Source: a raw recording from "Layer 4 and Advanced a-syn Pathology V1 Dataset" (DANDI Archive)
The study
Alpha-synuclein preformed fibrils, which seed Lewy-like aggregates, were injected into mouse primary visual cortex (V1), and neuronal calcium was imaged there in vivo: layer 4 at 3-6 months after injection, and other mice at an advanced stage of pathology.

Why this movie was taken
It is one of many recordings collected to follow V1 activity, here a visual stimulation run at 4 months (labelled DG, read as drifting gratings). Stimulus times are not stored, and the file does not say whether this mouse got fibrils or was a control. Live Scnn1a-Cre:GCaMP8s mouse, two-photon. GCaMP8s, mainly in layer 4 excitatory neurons, brightens when they fire; it does not label aggregates. Left: fluorescence, fixed contrast. Right: same field, dF/F above each pixel's 30th percentile in this clip, 0% black to +108% white; fine speckle is noise, embossed edges are tissue motion. The clip is an excerpt (raw frames 824-1423 of 1500, 10 Hz), 4 frames averaged into each, 0.4 s apart, 0-59.6 s; rigidly aligned, smoothed and downsized. Bleaching uncorrected; scale unknown; the view may be rotated or mirrored. Not chosen for content; it may be uneventful.

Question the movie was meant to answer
Which cells, if any, change in calcium signal during the run, when, and are changes shared or separate across the field?

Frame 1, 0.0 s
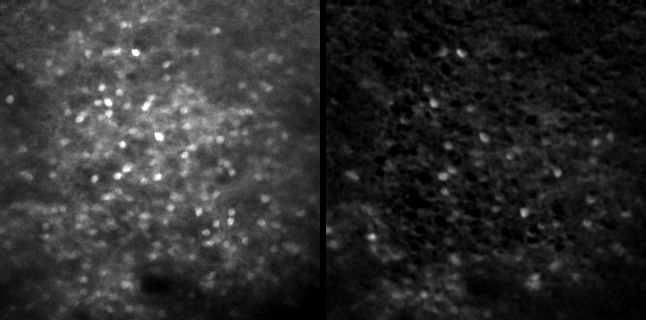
Layer 4 excitatory neurons are the main cortical entry point for visual signals: thalamic axons drive them, they excite one another, and local inhibitory cells, not labelled here, limit how many fire. Spikes open voltage-gated calcium channels, and GCaMP8s in the cytoplasm brightens as calcium enters, then dims over some hundreds of milliseconds as pumps clear it. The compact bright bodies are somata, and the haze between them is neuropil, the mixed dendrites and axons of labelled cells. The dark patch among the lower cells is probably a blood vessel or its shadow. In other work, V1 cells respond to gratings of particular orientations, so drifting gratings should recruit different subsets in turn. The recording asks how such activity looks months into a study of alpha-synuclein seeding, though this mouse may be a control.

At this moment somatic activity is sparse over a modestly raised neuropil. A scattered minority of somata sit well above their own baselines, including a close pair near the middle, while most neighbours stay low. The neuropil signal is above baseline across much of the field, which suggests some shared synaptic and dendritic activity. Several somata with strong raw fluorescence show little dF/F, so their brightness probably reflects indicator content or resting calcium more than current firing. One frame cannot separate rising from decaying transients, or tell whether a stimulus is on.

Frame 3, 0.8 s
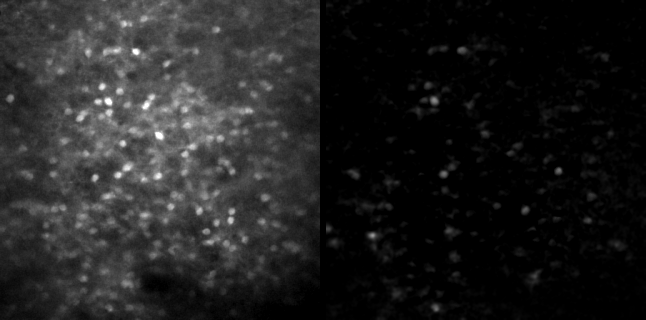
The network is quieting: most of the somata above baseline at the start lose signal over 0.8 s, as expected if firing slows and pumps clear the calcium. The cell just above the middle and its smaller neighbour fade most clearly. One member of the close pair and two cells farther along the field hold more of their signal, so they either kept firing or had larger calcium loads to clear. No soma shows a convincing new transient.

The diffuse neuropil signal also drops, mostly within the first 0.4 s. This could be the tail of shared synaptic and dendritic activity, perhaps from a stimulus or an arousal change. However, the dark-edged cells at the start and their slight displacement since show tissue movement, and a small focus change could produce part of this field-wide fall.

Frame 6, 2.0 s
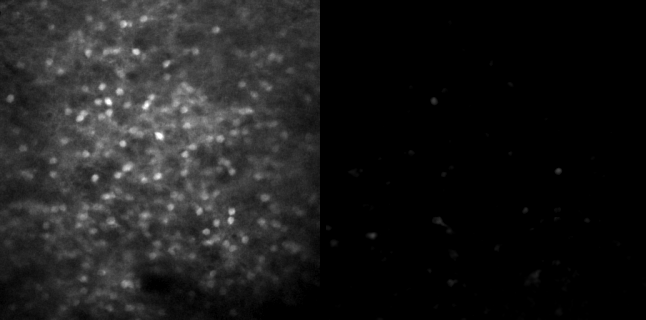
The labelled population has now settled close to its baseline, and the last step was shared rather than cell by cell. The scattered somatic and neuropil signals persist through 1.2 s, then most drop together within 0.4 s and stay low. Ending a common synaptic drive would lower calcium across dendrites and somata, and GCaMP8s is fast enough to follow much of that fall. Raw fluorescence falls by about 14% overall and by similar fractions in nearly all cells, while the cells hardly shift and keep their pattern. Lost focus is therefore an unlikely cause, although a brightness change common to the whole field cannot be excluded.

A few neurons stand apart. One bright soma in the upper cluster, and two others well separated across the field, still hold calcium above baseline, suggesting continued firing or slower clearance in individual cells. By 2.0 s a small, elongated patch in the lower half brightens slightly, possibly a soma with adjoining neuropil starting a weak response; one frame cannot confirm it. The most fluorescent soma near the middle stays bright with almost no dF/F, as expected for a steady resting signal.

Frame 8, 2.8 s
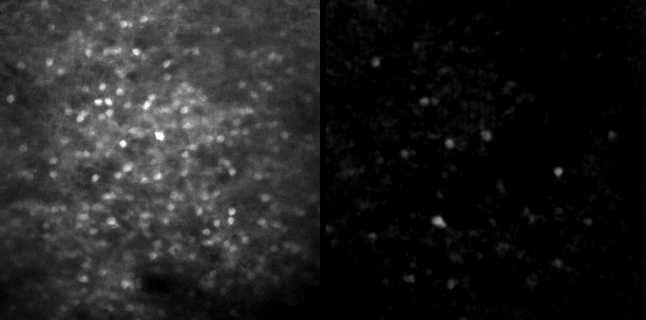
A new, sparse group of layer 4 neurons is becoming active out of the quiet state. The elongated patch in the lower half proves to be a real transient: a soma with a short extension that climbs at 2.4 s and again by 2.8 s. GCaMP8s rises much faster than this, so the climb suggests spikes accumulating over several hundred milliseconds. A few separated somata join it, some clear only at 2.8 s, and the persistently active cell to one side strengthens. In the upper cluster, one soma fades as its immediate neighbour rises, so adjacent cells are not simply driven together.

The most fluorescent soma near the middle now rises too, so the earlier reading of its signal as steady holds only for that moment. Neuropil lifts faintly at 2.4 s, perhaps shared synaptic input, though a small frame shift could contribute. The selective recruitment would fit a grating preferred by these cells, but spontaneous firing is equally possible.

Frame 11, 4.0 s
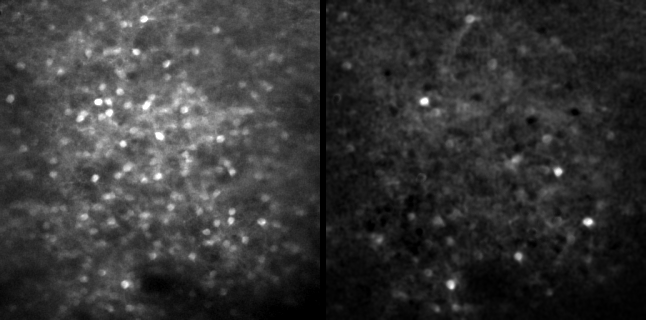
The network shifts from isolated firing to a shared rise in neuropil calcium, with a new set of strongly active neurons on top. The neuropil signal is faint at 3.2 s, spreads across most of the field by 3.6 s and holds or strengthens by 4.0 s, as expected if many labelled dendrites and axons become active together. Some somata stay near baseline and stand out as dark spots, which argues against a uniform brightness change. A grating onset or an arousal change could supply the common drive.

Individual cells join at different times. The rising soma in the upper cluster jumps by 3.6 s, and several cells in the lower half surge only at 4.0 s. At the top edge, a soma brightens together with a thin curved process, probably its dendrite carrying spike-driven calcium. The persistent cell continues, while the elongated lower soma and the most fluorescent middle cell fade, so membership turns over even as background activity rises.

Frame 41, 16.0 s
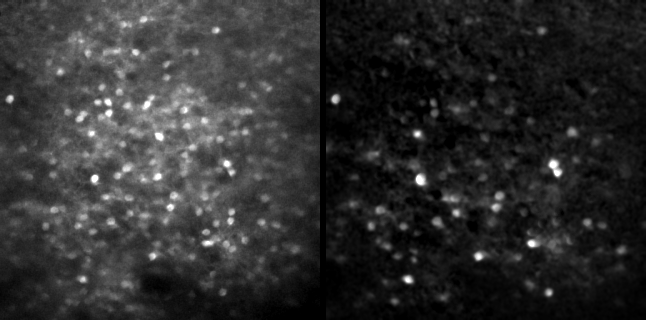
The layer 4 population pulses together several more times and ends with many more active somata than at 4.0 s, but less neuropil signal. Neuropil calcium collapses soon after 4.0 s, peaks again near 7.2-8.0 s with another set of somata, is almost gone at 9.6 s, and peaks near 11.2 s and 14.8-15.6 s, with a smaller rise around 13 s. The main peaks lie roughly 4 s apart. A repeating grating schedule would pace them this way, although an internal rhythm could too.

Somata turn over on top of these pulses. By 13.6 s a new set is strong, including cells at opposite sides of the field and one left of the middle that had been a faint ring, its nucleus probably excluding indicator. That cell stays bright to 16.0 s, suggesting sustained firing, with faint processes nearby that are probably its dendrites. A second set joins by 15.2 s as neuropil rises; the neuropil falls by 16.0 s while many somata hold, so shared input may have recruited cells that then kept firing. The cell persistently active earlier was quiet at 12.0 s and re-brightens by 16.0 s, slightly after its immediate neighbour. Motion-streaked edges make the finer neuropil changes less certain.

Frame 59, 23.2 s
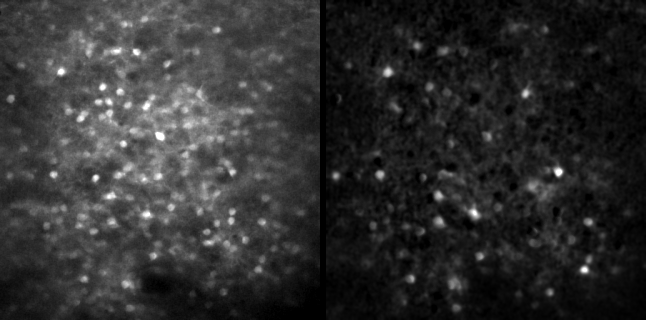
The layer 4 network passes through two deep lulls with a pulse between them, then rebuilds activity with a largely different group of neurons. Neuropil calcium is nearly gone at 17.6 s, peaks modestly around 19.6 s, declines by 20.8 s and almost disappears again at 21.6 s, when only a few somata remain above baseline. The lulls and peaks keep the spacing of about 4 s seen before, so loss and return of a shared synaptic drive, possibly a repeating grating, would explain them. The cells stay in register and keep their pattern at 21.6 s, so a focus change is unlikely; a brightness change common to the field cannot be excluded.

Recovery is less uniform: neuropil rises first in part of the lower half at 22.4 s and spreads by 23.2 s, suggesting local recruitment before broader drive. Two lower-half somata brighten sharply by 22.8 s, as does an upper cell with a short process, probably its dendrite.

The cell left of the middle dims by 19.2 s, re-brightens at 20.8 s and fades again, so it fires in episodes. Of the side pair active at 16.0 s, only one is strong at 23.2 s, so neighbours can still separate.

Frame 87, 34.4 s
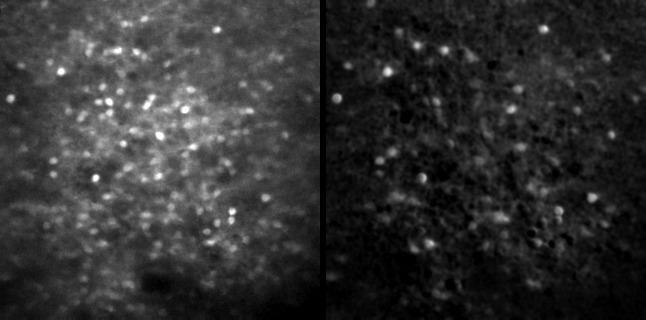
Layer 4 activity fades after a pulse at 23.6 s into several seconds of weak shared signal, then returns as a quick relay of cells; by 34.4 s the strongest lower-half neurons of 23.2 s are quiet. From 25.6 to 30.0 s neuropil calcium shows only small, brief rises, and the pulse expected near 28 s barely appears. A stimulus that drives these cells poorly or a change of brain state could weaken it.

From 30.4 s the top-edge soma lights a long curved process, probably its dendrite carrying spike-driven calcium as at 4.0 s. The most fluorescent middle soma climbs at 30.8 s and peaks around 31.2 s; a nearby soma follows and is still strong at 32.0 s alongside another cell just above it. This staggering argues for separate firing histories, though it does not show that one cell drives the next.

Neuropil surges at 32.0 s and nearly vanishes by 33.2 s, while these somata fade more gradually, consistent with a brief shared input followed by cell-specific firing or clearance. By 34.4 s neuropil partly returns and other separated somata have risen, while the middle soma is near baseline. Embossed edges show that movement distorts individual frames here, so the discrete somatic transients are firmer evidence.

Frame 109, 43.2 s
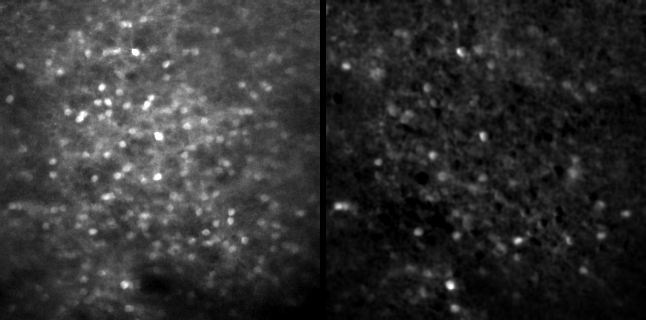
Layer 4 goes through two strong pulses with different neurons, then another lull, and comes out with few of the cells active at 34.4 s. At 35.2 s, as neuropil peaks, three somata become intense together: one near the middle, one in the lower half, and one right of the middle, the inner cell of the side pair active at 16.0 s. Neuropil nearly empties at 37.6 s, and by 38.4 s another set is strong, including a close pair above the middle and cells along one side. The pulses still come about 4 s apart, as repeated gratings could produce.

Neuropil collapses at 40.4 s, rebounds briefly at 40.8 s, and is nearly gone from 41.2 to 42.0 s, most completely in the lower half. Some cells ignore this lull. A lower soma, already fading by 40.0 s, re-brightens at 41.6 s, so it probably fires a second burst. In the close pair above the middle, one soma fades as its partner brightens, so neighbours again separate.

As neuropil recovers, the most fluorescent middle soma, dark at 39.2 s, climbs from 42.4 s. A cell beside the probable vessel rises at 42.8 s, and an upper soma is bright by 43.2 s.

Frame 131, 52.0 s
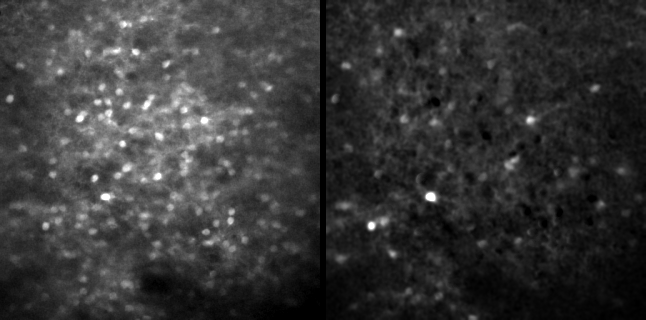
Layer 4 pulses again near 43.6 and 48.0 s, passes through its deepest lull so far and emerges with mostly different neurons active, while one neuron left of the middle spans the gap. That soma, weak at 43.2 s, is intense by 48.0 s, stands out even at 50.0 s and is strong again by 50.8 s with a faint process beside it, probably its dendrite. Repeated bursts or prolonged firing could sustain it.

Neuropil calcium is nearly gone at 45.6 s, returns to a peak at 48.0 s and collapses by 48.4 s while several somata hold until 48.8 s, as if shared drive ended before cell-specific calcium cleared. By 50.0 s nearly everything lies below baseline and the raw field is dimmer. The cells keep their pattern despite a small sideways shift, so lost focus is unlikely, but a brightness change common to the field could deepen the lull and the persistent cell's dip.

A new, strong lower-half soma appears by 50.8 s, and neuropil returns by 51.2 s. One soma right of the middle re-brightens by 52.0 s, but most of those just above the middle do not recover, so their firing probably ended. The formerly brightest middle soma is now dark. With peaks at 48.0 and 52.0 s, the roughly 4 s spacing continues and a repeating grating remains a plausible driver.

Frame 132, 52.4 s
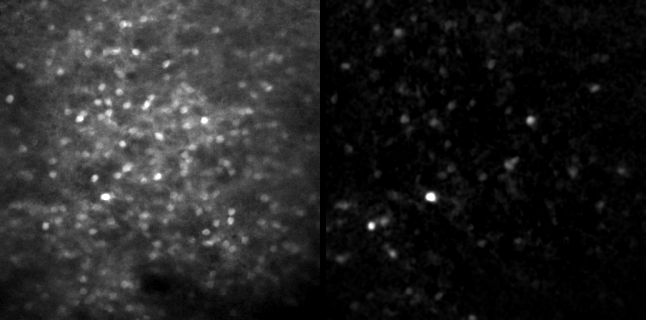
The shared layer 4 activity that returned by 51.2 s collapses again within 0.4 s, while the set of active neurons barely changes. Neuropil calcium falls to near baseline across the whole field, as it would if common synaptic drive stopped and labelled dendrites and axons cleared their calcium. The raw field dims by about 14% at similar fractions everywhere. The tissue hardly moves in this step, so movement is an unlikely cause, although a brightness change common to the field cannot be excluded.

The neurons active at 52.0 s mostly remain above baseline. The soma left of the middle is almost untouched: its raw fluorescence falls only about 2%, so its own calcium stays high as the shared signal drops. The strong lower-half soma and the one right of the middle dim but persist, as does the small cluster below the latter. Their loss may be partly the shared drop, including neuropil signal overlying them, so it need not mean they stopped firing. No neuron is convincingly recruited; faint somata now stand out mainly because the surrounding neuropil has darkened.

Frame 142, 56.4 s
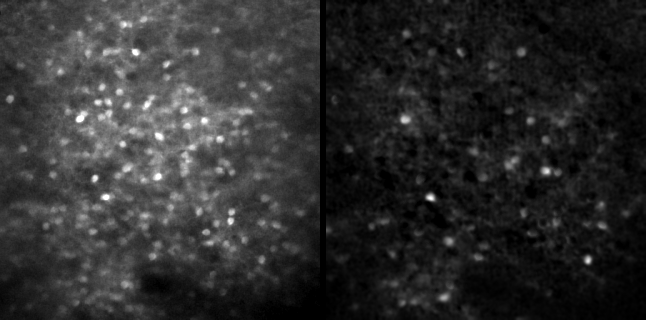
Layer 4 sinks deeper into its lull after a brief rebound at 52.8 s, then rebuilds with other neurons while the most persistent one eases but stays strongly active. By 53.6 s neuropil calcium is essentially absent, yet the soma left of the middle stays intense and the one right of the middle persists, so their activity or residual calcium outlasts the shared drive. The strong lower-half soma instead fades over the same seconds and does not regain its strength.

Neuropil returns in patches from 54.0-54.4 s, around the upper cluster and part of the lower half, then spreads by 55.2 s, suggesting local recruitment before broader input. Embossed edges show that movement distorts this spread.

In a pair right of the middle, the outer soma rises first and its inner neighbour joins by 55.6 s; by 56.4 s the inner cell dominates, showing separate timing. A lower cluster brightens only briefly, perhaps partly through motion, while an isolated lower soma and an upper one are strong by 56.4 s. The persistent neuron has declined from about 90% to 70% above its baseline, probably as its firing slows somewhat. Repeated gratings or spontaneous turnover would both fit, and the slow rebuild makes this cycle less regular than those before it.

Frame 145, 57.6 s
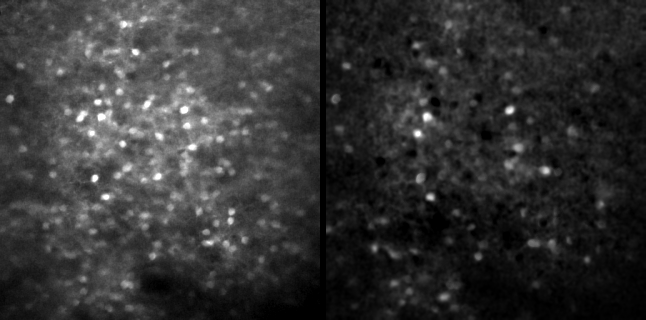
Layer 4 activity passes to a new group of neurons centred on the upper cluster while some of the previous group drop out. The upper soma strong at 56.4 s fades partly within 0.4-0.8 s. Two close neighbours take over in sequence: one is faint at 56.8 s and intense by 57.2 s, and the other reaches similar strength only at 57.6 s. Farther across the field, a soma climbs through every step and another rises below it. Staggered onsets point to separate firing histories, even among adjacent cells.

Neuropil calcium rises around the upper cluster and toward the middle, but less in the lower half, so the shared drive is probably regional. Several somata stay dark within it, which argues against a simple brightness change.

In the pair right of the middle, the inner cell holds as its partner fades; the isolated lower soma also winds down. The ring-like soma left of the middle, the one that fired in episodes from 13 to 21 s, brightens again with fine processes beside it, suggesting renewed firing. The persistent neuron next to it is a separate cell and stays bright, slightly weaker than at 56.4 s. A new grating or spontaneous turnover fits equally.

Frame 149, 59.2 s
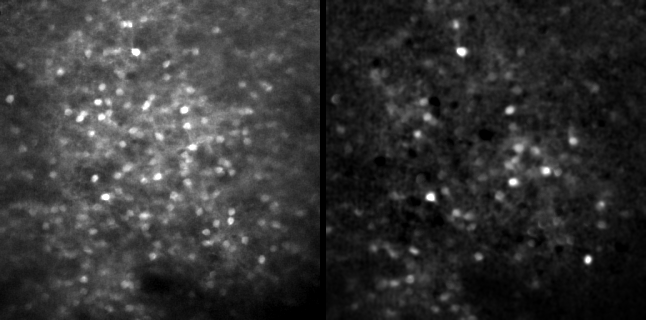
Layer 4 activity passes from the upper cluster to a few widely separated neurons. The two neighbours that took over earlier hold until 58.0 s, then fade partly over the next second, so their firing probably slows as pumps clear calcium. By 58.4 s, a soma near the top edge jumps from near its surroundings to intense, with a thin process that is probably its dendrite carrying spike-driven calcium. Another right of the middle switches on in the same step, and the persistent neuron left of the middle strengthens again with a short process. The isolated lower soma, which had been winding down, instead climbs gradually from 58.0 to 59.2 s.

Neuropil peaks at 58.4 s and falls by 58.8 s while these somata stay bright, then recovers mainly right of the middle at 59.2 s with several nearby cells, suggesting regional input. In that last step a second soma, closer to the top edge, also switches on, near the process of the first. The near-synchronous onsets could reflect a new grating or a spontaneous population event. The ring-like neuron fades from 58.0 s, so its renewed firing was brief.

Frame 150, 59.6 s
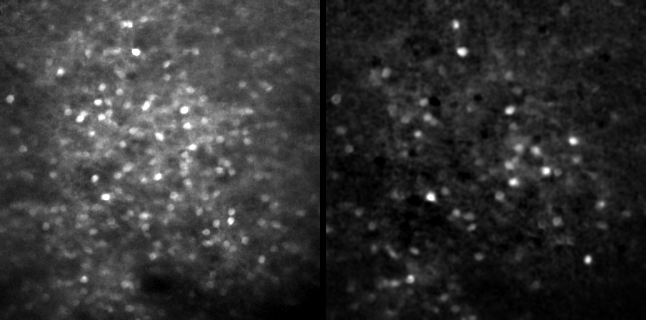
Layer 4 keeps nearly the same active set over this last step, with a little further recruitment right of the middle. The intense persistent soma left of the middle, both somata near the top edge and the bright pair right of the middle all hold, so these cells are either still firing or clearing large calcium loads; the brightest sit near the display limit, where modest changes would be hidden. Around the pair, a soma at the outer side of this group and another just above it strengthen, while one close by fades slightly, so even here the cells do not move together. A separate soma beyond this group becomes clearer, and several lower cells dim.

Neuropil right of the middle stays slightly raised, which fits continuing regional input. The tissue hardly shifts in this step, so the gains are probably real calcium changes. The clip ends mid-episode. Across it, shared pulses about 4 s apart make repeated stimulation a likely pacemaker, but without stimulus times no cell here can be assigned to a grating.

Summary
Layer 4 excitatory neurons pool thalamic and recurrent input, and their spikes admit calcium that GCaMP8s reports. Here a sparse, changing minority of somata fire over neuropil activity that rises and falls across much of the field. Shared lulls come near 1.6, 5.6, 9.6, 17.6, 21.6, 25.6, 29.6, 33.2, 37.6, 42.0, 45.6, 50.0 and 53.6 s, with pulses between them that usually recruit mostly different neurons. Pulses are weak from 26 to 30 s, and the last one builds slowly to 58.4 s. One soma left of the middle is strong from 48 s to the end, easing from about 95% to 65% above its baseline before brightening again at 58.4 s. From 57.2 s activity passes from the upper cluster to separated neurons and a group right of the middle, still active at 59.6 s.

The pulses recur every 4.0 s with nearly constant timing, and the field dims abruptly, by 8.5% on average, in the 0.4 s after most peaks. Three other runs of this dataset, two from other mice, show a rhythm of 3.9-4.1 s; another run of this mouse shows it only weakly. A common stimulus schedule explains this better than an internal rhythm. In other work, layer 2/3 neuropil responds to gratings more reliably than nearby somata do [PMC5519560], which would fit steady neuropil pulses with changing cells.

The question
Partly answered. Many somata change, and their timing is both shared and separate. Shared change is mainly neuropil, paced at about 4 s. Somata share this timing loosely: about three quarters of their sharp rises fall in the rising and peak part of the cycle, when neuropil is also climbing. Separate change is which cells join: the strong cells at 4.0 s and 34.4 s are largely different sets, close neighbours rise in sequence at 57.2-57.6 s, and one member of a pair can fade as its partner brightens. Some cells return, such as the upper soma active at 0.0 and 59.6 s. Tissue movement is no greater at any part of the cycle and does not track the brightness changes, so it is unlikely to make the pulses, though it distorts some frames. A brightness change common to the field could add to the sharp falls, which are nearly uniform; uneven rises and somata that stay dark within pulses argue against it as the whole cause. Without stimulus times, no response can be assigned to a grating, and without treatment status nothing can be attributed to alpha-synuclein.

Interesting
First, shared pulses recur every 4.0 s. Confidence is high in the recurrence and moderate that a stimulus paces it. Align it with stimulus, running and pupil records.

Second, a soma right of the middle has two strong transients, starting near 15 s and 35 s, each followed by a weaker tail; the second tail lasts until about 41 s. The gap is about five pulses, so a preferred stimulus could have returned. However, the rest of the population does not repeat between those two pulses, nor at any delay from 8 to 36 s, as repeated identical stimuli with reliable cells would predict. Confidence is high in the transients, low in tuning. Test with the full run, stimulus order and neuropil-corrected traces.

Third, the neuron left of the middle outlasts the population lulls at 50.0 and 53.6 s. At 52.4 s it loses only about 2% of its fluorescence while the field loses 14%. It could receive separate input, be unusually excitable or clear calcium slowly. Confidence is high in the persistence, low in its cause. Targeted recording would separate firing from clearance; registered aggregate staining in mice of known treatment could test any link to pathology.

